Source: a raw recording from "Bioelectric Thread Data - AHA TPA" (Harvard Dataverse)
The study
Fibrin threads seeded with human iPSC-derived cardiomyocytes (WTC-GCaMP6f) and 5% cardiac fibroblasts are meant to carry excitation between pieces of heart tissue. The deposit covers different cell densities, purities and maturation protocols; this thread was in RPMI/B27 (inferred from file names).

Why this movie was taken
It is one of repeated trials on one thread, unpaced or paced at 0.5-2 Hz, so trials are not independent. This one is paced at 1.75 Hz, site logged as "top right": 14 pulses, first at 0.55 s, then every 0.570 s. Four panels show one field; channel identities are inferred. Top: voltage dye di-4-ANEPPS, raw (left) and -dF/F 0-2% (right), dominated by motion and vibration and not a reliable voltage readout. Bottom: GCaMP6f, raw (left) and dF/F 0-19.2% (right), bright = higher calcium. Change runs black-purple-orange-pale yellow against a running baseline (2 s top, 4 s bottom), lightly smoothed, damped in dim areas. 60 µm per pixel before 2x enlargement; 409 frames of 20 ms (averaged from 1 ms), 0-8.18 s, the whole recording. Motion is uncorrected; glow beside tissue can be scattered light. Use of a contraction blocker is not recorded.

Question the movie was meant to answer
Does calcium in the thread change during 1.75 Hz pacing, and if so where, when, and with what relation to the stimuli?

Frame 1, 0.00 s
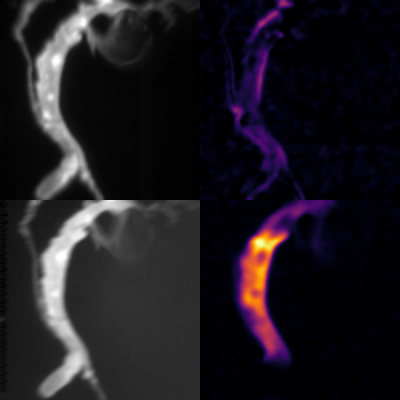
The thread is a fibrin scaffold carrying human iPSC-derived cardiomyocytes with a few fibroblasts. In coupled cardiomyocytes generally, an action potential passes through gap junctions and opens L-type channels; the calcium entering triggers release from the sarcoplasmic reticulum, and the rise drives contraction until SERCA and the sodium-calcium exchanger clear it. GCaMP6f reports that calcium with a lag, so it shows where cells have been excited but blurs the exact moment. Pacing at 1.75 Hz asks whether these cells can respond and recover every 0.57 s, and whether they do so together.

The thread is already active: calcium is high along its middle stretch 0.55 s before the first logged pulse, so no logged pulse evoked it. A spontaneous beat is possible, but in two unpaced trials this thread beat only once in 8 s, so stimulation that began before the recording is a likelier source. Calcium is highest near the upper bend, moderate toward the lower junction, and much lower in the upper arm. The short side branch and thin strand show no detectable rise. The abrupt upper border could be a wavefront, a late phase of recovery, or a change in cell density or coupling; one frame cannot say which. Two small gaps in the signal coincide with bright spots in raw GCaMP6f, where high resting fluorescence probably dilutes the fractional change.

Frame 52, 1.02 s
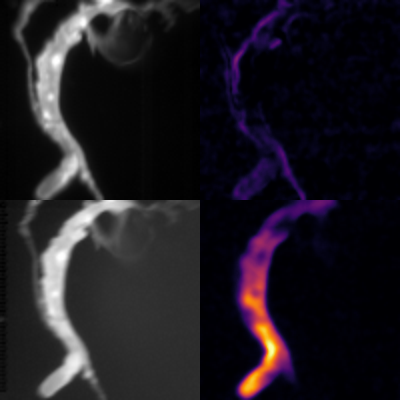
The thread is conducting calcium waves from the upper arm through the bend to the lower junction and into the side branch. The wave under way at the start reached the branch as calcium fell in the upper-middle stretch. A second took the same route: it rose in the far arm at about 0.17 s and in the bend by 0.42 s, before the first logged pulse at 0.55 s, so that pulse did not start it. It lit the middle by 0.60 s, the lower stretch by 0.70 s and the branch by 0.88 s. The far arm rose again at 0.70 s, 0.15 s after the pulse, and that response is now close to the bend, whose calcium is at its lowest between beats.

The two arm rises are about 0.53 s apart, and the earlier one falls where a pulse one period before the first logged one would place it. As this thread rarely beats unpaced, pacing had probably begun before the recording. The branch's rises are 0.78 s apart, so downstream cells follow at longer intervals than the arm.

A delay of about 0.46 s from bend to branch over roughly 9 mm implies slow conduction, about 2 cm/s, probably from weak coupling or immature sodium current. The abrupt border recurs in place, favouring a local density or coupling change. The side branch, dark at the start, simply lay ahead of the wave.

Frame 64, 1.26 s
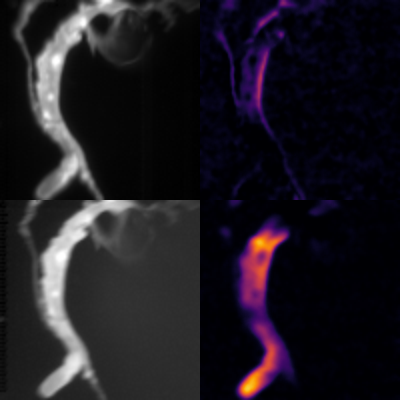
The thread now carries two waves at once: the second is clearing from the lower stretch and side branch while a third spreads down from the bend. Calcium at the bend turned upward just before 1.06 s and rose fastest near 1.08 s, before the 1.12 s pulse, so that pulse did not start it. It follows the arm's rise at 0.70 s, so the 0.55 s pulse is its likely source, with about 0.5 s spent reaching the bend. By 1.26 s the wave has filled most of the middle stretch, while the narrow segment below it is low.

The bend rises about 0.66 s after its previous rise, although the arm's two rises were only 0.53 s apart. Travel from far arm to bend has lengthened from about 0.25 to 0.38 s, probably because cells on the way are still recovering when the next beat arrives.

The middle never fully clears between waves, suggesting calcium removal by SERCA and the exchanger barely keeps up. The inner side leads, but the voltage-dye panel shows an edge artefact there, so motion, probably contraction, may exaggerate that lead.

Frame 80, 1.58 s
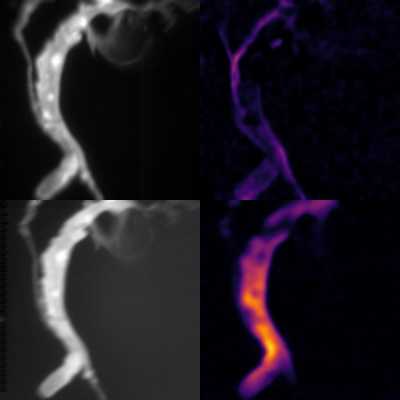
The thread has carried the third wave from the middle stretch to the lower junction while the cells behind it recover. Calcium peaks near the bend first, fills the lower stretch between 1.36 and 1.48 s, and is now highest just above the junction, again a few cm/s. The side branch finishes clearing the second wave, is nearly dark at 1.48 s, then starts rising again. Lower cells recover further between beats than the middle does, so my remark that calcium removal barely keeps up applies mainly to the middle.

The upper arm has begun a separate, weaker rise. It appears at the far end by about 1.26 s and spreads toward the bend, which is still falling, so this is probably a fourth wave approaching. It follows the 1.12 s pulse by about 0.14 s, and the arm's previous rise followed the 0.55 s pulse by 0.15 s, so the arm is probably captured near the logged site. A dim gap still separates arm from bend, perhaps poorly coupled tissue that delays conduction.

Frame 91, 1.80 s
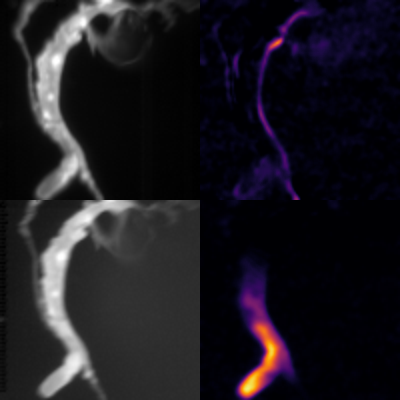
The third wave has completed its run into the side branch, but the expected fourth wave has not followed. Calcium in the branch climbs steeply to about 1.72 s and is still near its peak, while recovery sweeps down behind it: the bend is back near baseline, the upper middle is fading, and the junction remains high.

The upper arm's weak rise faded by 1.80 s without reaching the bend, so calling it an approaching wave was wrong. Excitation probably failed at the dim gap, where weak coupling or a bend still refractory from the third wave could block it; a local response that never propagated is also possible. The bend has now gone over 0.7 s without rising, so it is not following every pulse. The 1.69 s pulse has produced no visible rise after 0.11 s, too early to call failure.

With no new wave, the bend cleared well, so the earlier residue there probably reflected short intervals more than poor calcium removal. Shifting edges in the voltage panel suggest the thread is moving.

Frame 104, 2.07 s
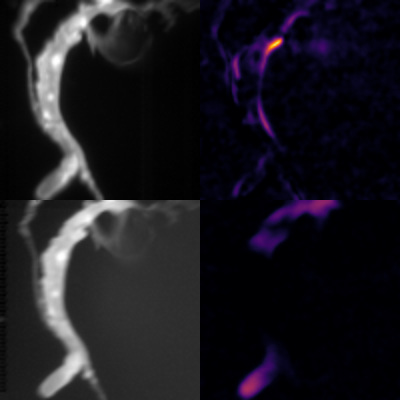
The thread is launching a new wave: excitation has crossed the upper arm and now reaches the bend, where the previous arm response died out. The far end of the arm rises by 1.84 s, about 0.15 s after the 1.69 s pulse, and calcium spreads along the arm at roughly 2 cm/s. A separate patch then appears in the bend between 2.02 and 2.07 s, beyond the dim gap.

The arm has now risen within 0.2 s of all three logged pulses, which strengthens the case for local capture. The bend has rested about 1 s since its last rise, so longer recovery probably let excitation through. That favours refractoriness over permanently broken coupling: in a 1 Hz trial of this thread every beat crosses here without extra delay. The block is therefore intermittent, though its pattern is not yet clear. The pulse-to-bend delay is under 0.4 s here, against about 0.5 s for the 0.55 s pulse, when the bend had rested only about 0.66 s, as incomplete recovery would produce.

Downstream, the middle has returned to baseline, and the junction and branch are clearing the third wave.

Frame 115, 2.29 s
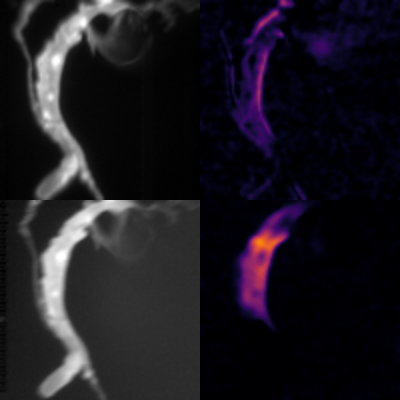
The wave that crossed from the upper arm is now propagating fully: the bend and most of the middle stretch have been recruited in sequence, so this crossing was not a local response. The calcium front advances about 5 mm in 0.22 s, or 2-2.5 cm/s, without an obvious pause, matching earlier waves and fitting cell-to-cell conduction. The bend keeps climbing behind it to the highest calcium in the thread, while the far end of the arm is already recovering.

Arm and bend signals now join along the outer side, leaving a dim patch on the inner side. The gap is therefore only partial, and excitation may cross by a restricted route that is prone to failure, though high resting fluorescence could also dim the patch.

The side branch finishes clearing the third wave by about 2.25 s, leaving the lower thread at baseline ahead of the front. The 2.26 s pulse arrives with calcium still raised in the nearer arm and bend; 0.03 s later there is no visible new rise, too soon to judge capture.

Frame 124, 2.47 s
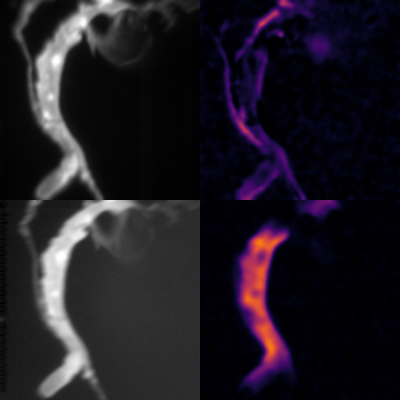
The thread is completing the wave that crossed from the arm while its far end starts another response. Calcium reaches the junction by about 2.41 s and enters the side branch by 2.45 s, advancing at roughly 2.5-3 cm/s. The lower stretch climbs to match the bend, which is just past its peak, so most of the thread is now high at once. A diffuse voltage-dye signal runs slightly ahead of calcium into the lower stretch and branch. That order fits depolarization triggering release, but movement could also produce it.

The far arm rises again by 2.41 s, about 0.15 s after the 2.26 s pulse, while the nearer arm recovers. Four successive arm rises at the pacing interval, each about 0.15 s after a pulse, make local 1:1 capture likely. The dim gap is the probable weak link: this response is approaching a bend that is still loaded with calcium and possibly refractory. It may cross slowly, as after the 0.55 s pulse, or fail, as after the 1.12 s pulse.

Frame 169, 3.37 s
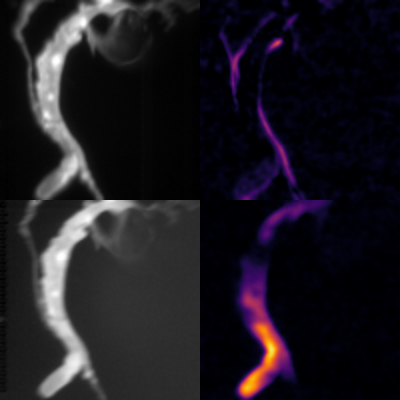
The weak link between arm and bend now passes a second consecutive beat, but more slowly. The arm response to the 2.26 s pulse spreads along the arm by 2.61 s and re-excites the bend by 2.77 s. The resulting wave then fills the middle by 3.07 s and the junction and branch by 3.21-3.37 s.

Pulse-to-bend delay was under 0.4 s for the 1.69 s pulse and about 0.5 s for the 2.26 s pulse, with most of the added time lost at the gap itself. The arm rises again at about 2.97 s after the 2.83 s pulse, yet at 3.37 s, 0.54 s after that pulse, its calcium stops at the gap and the bend is dark. Lengthening delays before a possible drop resemble Wenckebach conduction, probably because weakly coupled or partly refractory cells recover less before each beat. The crossing before the first failure, after the 0.55 s pulse, was equally slow, which fits the same pattern.

The third beat could still cross late.

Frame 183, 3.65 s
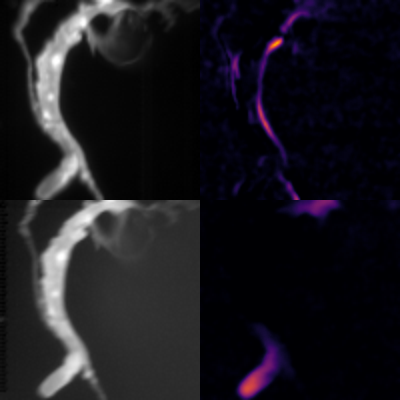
The weak link has now dropped a beat: the arm's response to the 2.83 s pulse dies at the gap. Its calcium drains from the far end toward the gap and is gone by about 3.55 s, while the bend stays dark. Excitation therefore reached the gap without crossing, and the late crossing I left open did not happen. Two crossings, the second slower, followed by a failure fit 3:2 Wenckebach-like block, probably because the gap's cells recover less before each successive beat.

The arm still follows the pacing. Its far end rises again by 3.55 s, about 0.15 s after the 3.40 s pulse, and calcium is now spreading along it. The bend has rested nearly 0.9 s, so a Wenckebach pattern predicts a faster crossing this time.

Downstream, recovery follows the last wave's path: the middle clears first, leaving calcium only around the junction and, highest, in the branch. The voltage-dye signal strengthens along the middle's inner edge while calcium there is at baseline, more consistent with mechanical relaxation than depolarization.

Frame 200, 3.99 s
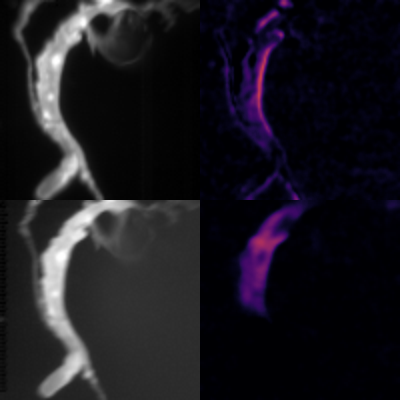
The rested bend has accepted the arm's next beat, launching a new wave through the thread. Arm calcium spreads without an obvious stop along the outer side, reaches the bend by about 3.81 s and fills most of the middle by 3.99 s, at roughly 2.5 cm/s. The inner side of the crossing stays dimmer, again favouring a restricted outer route, although high resting fluorescence could contribute.

The 3.40 s pulse reaches the bend in about 0.4 s, faster than the roughly 0.5 s before the dropped beat. This meets the Wenckebach prediction: the bend's calcium had about 1 s between rises, probably giving weakly coupled cells time to recover excitability. One reset still cannot prove a regular 3:2 cycle.

The branch clears by about 3.81 s, leaving recovered tissue ahead. Diffuse voltage-dye signal precedes calcium into the middle, consistent with depolarization but not separable from motion. The 3.97 s pulse is too recent to judge.

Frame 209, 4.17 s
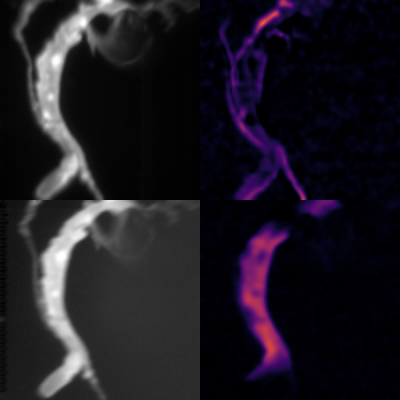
The thread is delivering the reset beat to its lower end while the arm starts the next one. Calcium runs down the lower stretch at roughly 2.5-3 cm/s, reaches the junction by about 4.11 s and is entering the side branch by 4.17 s. The cells just above the junction now have the highest calcium in the thread, while the bend has stopped climbing and only its arm-facing edge is draining.

The far arm rises by 4.09-4.11 s, about 0.13 s after the 3.97 s pulse. This is the seventh successive pulse followed at that short delay, so local 1:1 capture now looks secure. The new response approaches a bend that rose only 0.4 s ago; a Wenckebach pattern predicts a slow crossing, near 4.5 s.

The voltage-panel edge signal along the middle's inner side fades mostly by 4.17 s, after calcium has filled the middle, as outer-edge signal appears lower down. This probably reflects contraction following the calcium rise.

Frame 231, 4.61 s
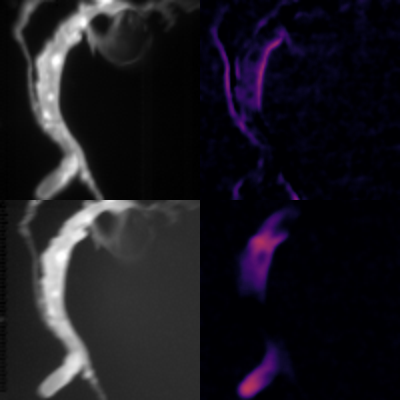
The weak link has passed the second beat after the reset, again slowly. The arm's response to the 3.97 s pulse spreads to the gap by about 4.39 s, just as bend calcium stops falling, still about half its rested rise above its paused level, and the bend rises between 4.39 and 4.47 s. That is close to 0.5 s after the pulse, against about 0.4 s for the preceding beat, so the slow crossing predicted near 4.5 s occurred. The bend's calcium had only about 0.65 s between rises, which fits lengthening conduction through incompletely recovered, weakly coupled cells.

The new front then moves into the middle at roughly 2 cm/s, slightly slower than the reset beat, perhaps because it follows closely behind recovery. Ahead of it the middle looks dark against its running baseline but has only partly recovered, while the old wave survives only at the junction and in the branch, which peaks around 4.4 s and is now draining. The 4.54 s pulse has produced no arm rise yet, within the usual delay. If the 3:2 pattern holds, its response should fail at the gap.

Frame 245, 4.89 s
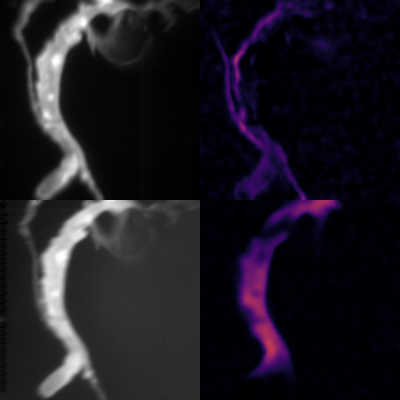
The thread is carrying the slow-crossing beat to its lower end while the arm answers another pulse, bringing the 3:2 prediction to its test. The front moves at only about 1.3 cm/s through the middle until 4.71 s, then at roughly 2.5 cm/s, reaching the junction by 4.85 s and just entering the branch at 4.89 s. Middle cells were probably still incompletely recovered and recruited slowly. The branch clears by about 4.75 s, so the wave meets recovered tissue.

The far arm rises between 4.65 and 4.71 s, 0.11-0.17 s after the 4.54 s pulse, extending local 1:1 capture. By 4.89 s its calcium nears the gap while the bend, which last rose about 0.45 s ago, is still draining. No crossing is visible; failure cannot yet be called.

Diffuse voltage-dye signal precedes calcium into the branch, consistent with depolarization, but the strongest edge signal switches from inner to outer side as the middle fills, pointing to contraction.

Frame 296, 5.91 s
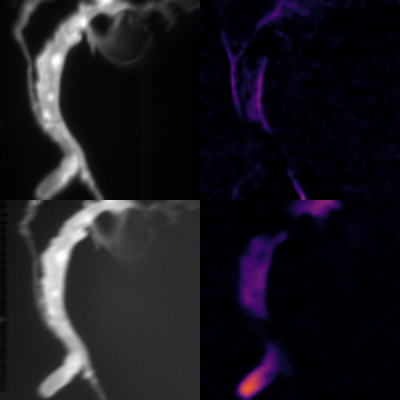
The weak link has settled into passing every beat, so my 3:2 prediction failed. The arm's response to the 4.54 s pulse reached the bend by about 5.01 s instead of dying at the gap. The 5.11 s pulse raised the far arm by about 5.25 s, and that response crossed by 5.55 s. These are the third and fourth crossings in a row since the reset, and the pulse-to-bend delay shortens slightly, from 0.48 to 0.44 s. The fixed 3:2 cycle is therefore wrong; the crossing probably sits near its rate limit, and excitability or action potential duration may have adapted to steady pacing. Another trial at this rate also gave way from 3:2 grouping to 1:1, so the change is probably real. A longer Wenckebach cycle remains possible, though delays that shorten argue against it.

Both waves continue downstream more slowly, at roughly 1.2-1.6 cm/s against about 2 cm/s for the reset beat. The thread carries successive beats at once, separated by a recovering band that travels toward the junction. At 5.91 s the branch holds the older beat, the middle the newer one, and the far arm has answered the 5.68 s pulse. Each region thus recovers enough to respond at 1.75 Hz, although calcium in the bend and middle falls only about halfway to its paused level between beats.

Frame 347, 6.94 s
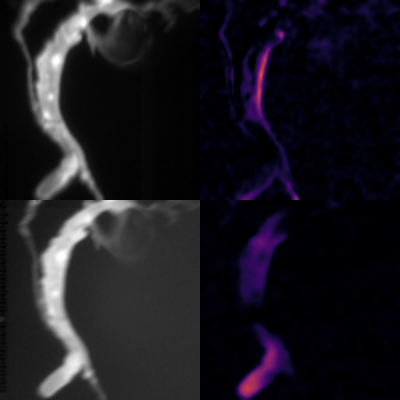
The thread now conducts as a stable 1:1 relay, with each arm response crossing the weak link and running through to the branch. The 5.68 s pulse's response reaches the bend's near edge by 6.09 s and the upper middle by 6.26 s. The 6.25 s pulse raises the far arm by 6.42 s, nears the gap by 6.60 s, has entered the bend by 6.78 s and fills most of the middle by 6.94 s. These are the fifth and sixth consecutive crossings since the reset, with pulse-to-bend delay steady near 0.43 s, so the longer Wenckebach cycle I left open looks less likely. The gap's cells probably recover just enough each time.

The bend and middle appear to reach only moderate calcium, whereas rested beats made the bend brightest. Most of this difference comes from recovery: between close beats their calcium stays well above its paused level, which lifts the running baseline and shrinks the displayed rise. Peak raw GCaMP6f is only about a tenth below that of rested beats, so any loss of sarcoplasmic reticulum release is small. Edge signals in the voltage panel recur in the same order each cycle, consistent with rhythmic contraction. The arm has no clear response yet to the 6.82 s pulse, within its usual delay.

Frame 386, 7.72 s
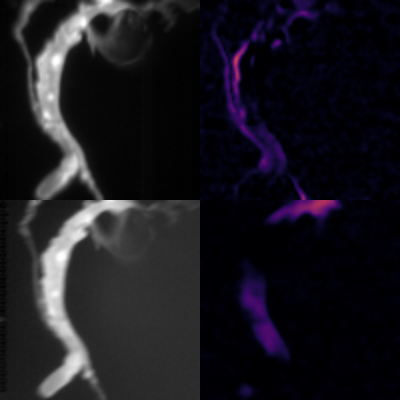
The thread holds its 1:1 relay. The 6.82 s pulse's response is in the far arm by 7.06 s, reaches the bend's near edge by 7.34 s, fills the upper middle by 7.46 s and nears the junction at 7.72 s, at about 1.5 cm/s. This is the seventh crossing in a row, again about 0.44 s after the pulse. With no progressive lengthening, the gap's cells seem to have settled at a steady, slow recovery just sufficient for this rate.

The previous beat, from the 6.25 s pulse, enters the branch only around 7.3 s. Transit from pulse to branch is thus over 1 s, nearly two pacing periods, so the branch is answering the pulse before last. Its signal is nearly dark by 7.72 s, while the arm already carries its response to the 7.39 s pulse.

Displayed calcium stays moderate in the bend and middle but higher in the arm. The arm drops fully back between beats, whereas bend and middle keep about 40-45% of a rested rise, so the running baseline trims their signal more than the arm's. Voltage-dye edges switch from inner to outer side each cycle, as rhythmic contraction and relaxation would produce.

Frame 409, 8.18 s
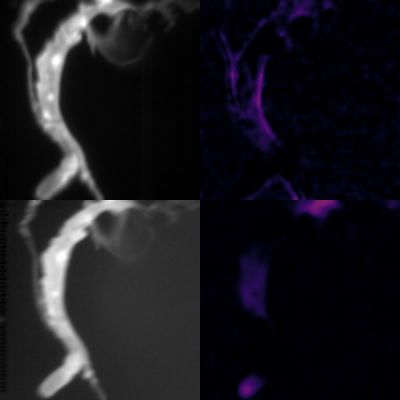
The thread ends the recording with three beats in flight: the branch is clearing the response to the 6.82 s pulse, the middle holds that to the 7.39 s pulse, and the far arm, lit by 8.10 s, answers the last pulse at 7.96 s. The oldest beat enters the branch between 7.80 and 7.88 s, about 1 s after its pulse, and peaks there near 8.04 s. The next reaches the bend's near edge by about 7.94 s, the eighth consecutive crossing, again slow, and then moves down the middle at roughly 1.5 cm/s. Its displayed rise is weak there, mainly because incomplete recovery between beats has lifted the running baseline; raw GCaMP6f late in the train peaks only slightly below rested beats, leaving little need for depleted stores.

Overall, pacing captures the arm locally after every pulse. Downstream cells follow only after a slow, rate-limited crossing, which failed after the 1.12 and 2.83 s pulses before settling to 1:1. Whether the last two beats reach the branch is unrecorded.

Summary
The cardiomyocytes relay excitation from cell to cell, with GCaMP6f calcium rises travelling from the upper arm through the bend and middle to the junction and side branch, at about 2 cm/s early and nearer 1.5 cm/s late. The thread is active before the first logged pulse: one wave fills the middle at 0.00 s and another leaves the arm at 0.17 s and reaches the bend by 0.42 s. The far arm rises about 0.15 s after every pulse from 0.55 s onward. A dim gap between arm and bend limits further travel. The 0.55 s response crosses slowly, the 1.12 s response fades there (by 1.80 s), the 1.69 and 2.26 s responses cross, the second more slowly, and the 2.83 s response fails (by 3.55 s). From the 3.40 s pulse on, eight consecutive responses cross, the first in about 0.37 s and the rest 0.43-0.48 s after their pulse. Successive beats then share the thread, separated by partly recovered cells. At 8.18 s the branch, middle and arm hold three different beats.

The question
Yes. Calcium changes along the thread, in order from arm to branch, reaching the branch 0.8-1.1 s after the pulse. The arm is time-locked to all 14 pulses (3.65, 4.89 and 8.18 s show its responses), whereas downstream tissue follows intermittently, then 1:1 (failures near 1.80 and 3.65 s; successive beats at 4.89 and 8.18 s). Two unpaced trials of this thread show one beat each in 8 s, starting in the middle stretch and spreading both ways, so capture is well supported. The arm rise at 0.17 s fits a pulse one period before the first logged one; pacing had probably begun before the recording, though no trigger confirms it. The voltage panel cannot confirm depolarization because motion dominates it.

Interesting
1. The gap drops beats early, then passes eight in a row. Another 1.75 Hz trial also changes from 3:2 grouping to 1:1; at 1 Hz every beat crosses without extra delay, and unpaced beats cross in reverse. The block is thus rate-dependent, and its cells may adapt to steady pacing, for example by shortening their action potentials. Confidence: high for the failures and rate dependence, low for the adaptation. Test: longer trains at several rates, with motion-corrected voltage imaging and connexin-43 staining of the gap.

2. Displayed calcium rises in the bend and middle are bright after rest but weak late in the train. Most of this is recovery and baseline: troughs stay about 44% of a rested rise above the paused level, while raw peaks fall only about 12%. Reduced sarcoplasmic reticulum release could explain at most the small remainder. Confidence: moderate to high for the baseline effect. Test: a fixed resting baseline, then caffeine pulses after different pacing durations.

3. As crossing becomes reliable, travel from bend to branch slows, from about 0.4 s for rested beats to 0.6-0.67 s late in the train. Speed that depends on recovery time is a likely cause; it has been used to explain travelling waves in rings of human iPSC-derived cardiomyocytes [PMC7031392]. Confidence: high for the slowing, moderate for the cause. Test: single early or late test pulses after a steady train, measuring speed against recovery interval.

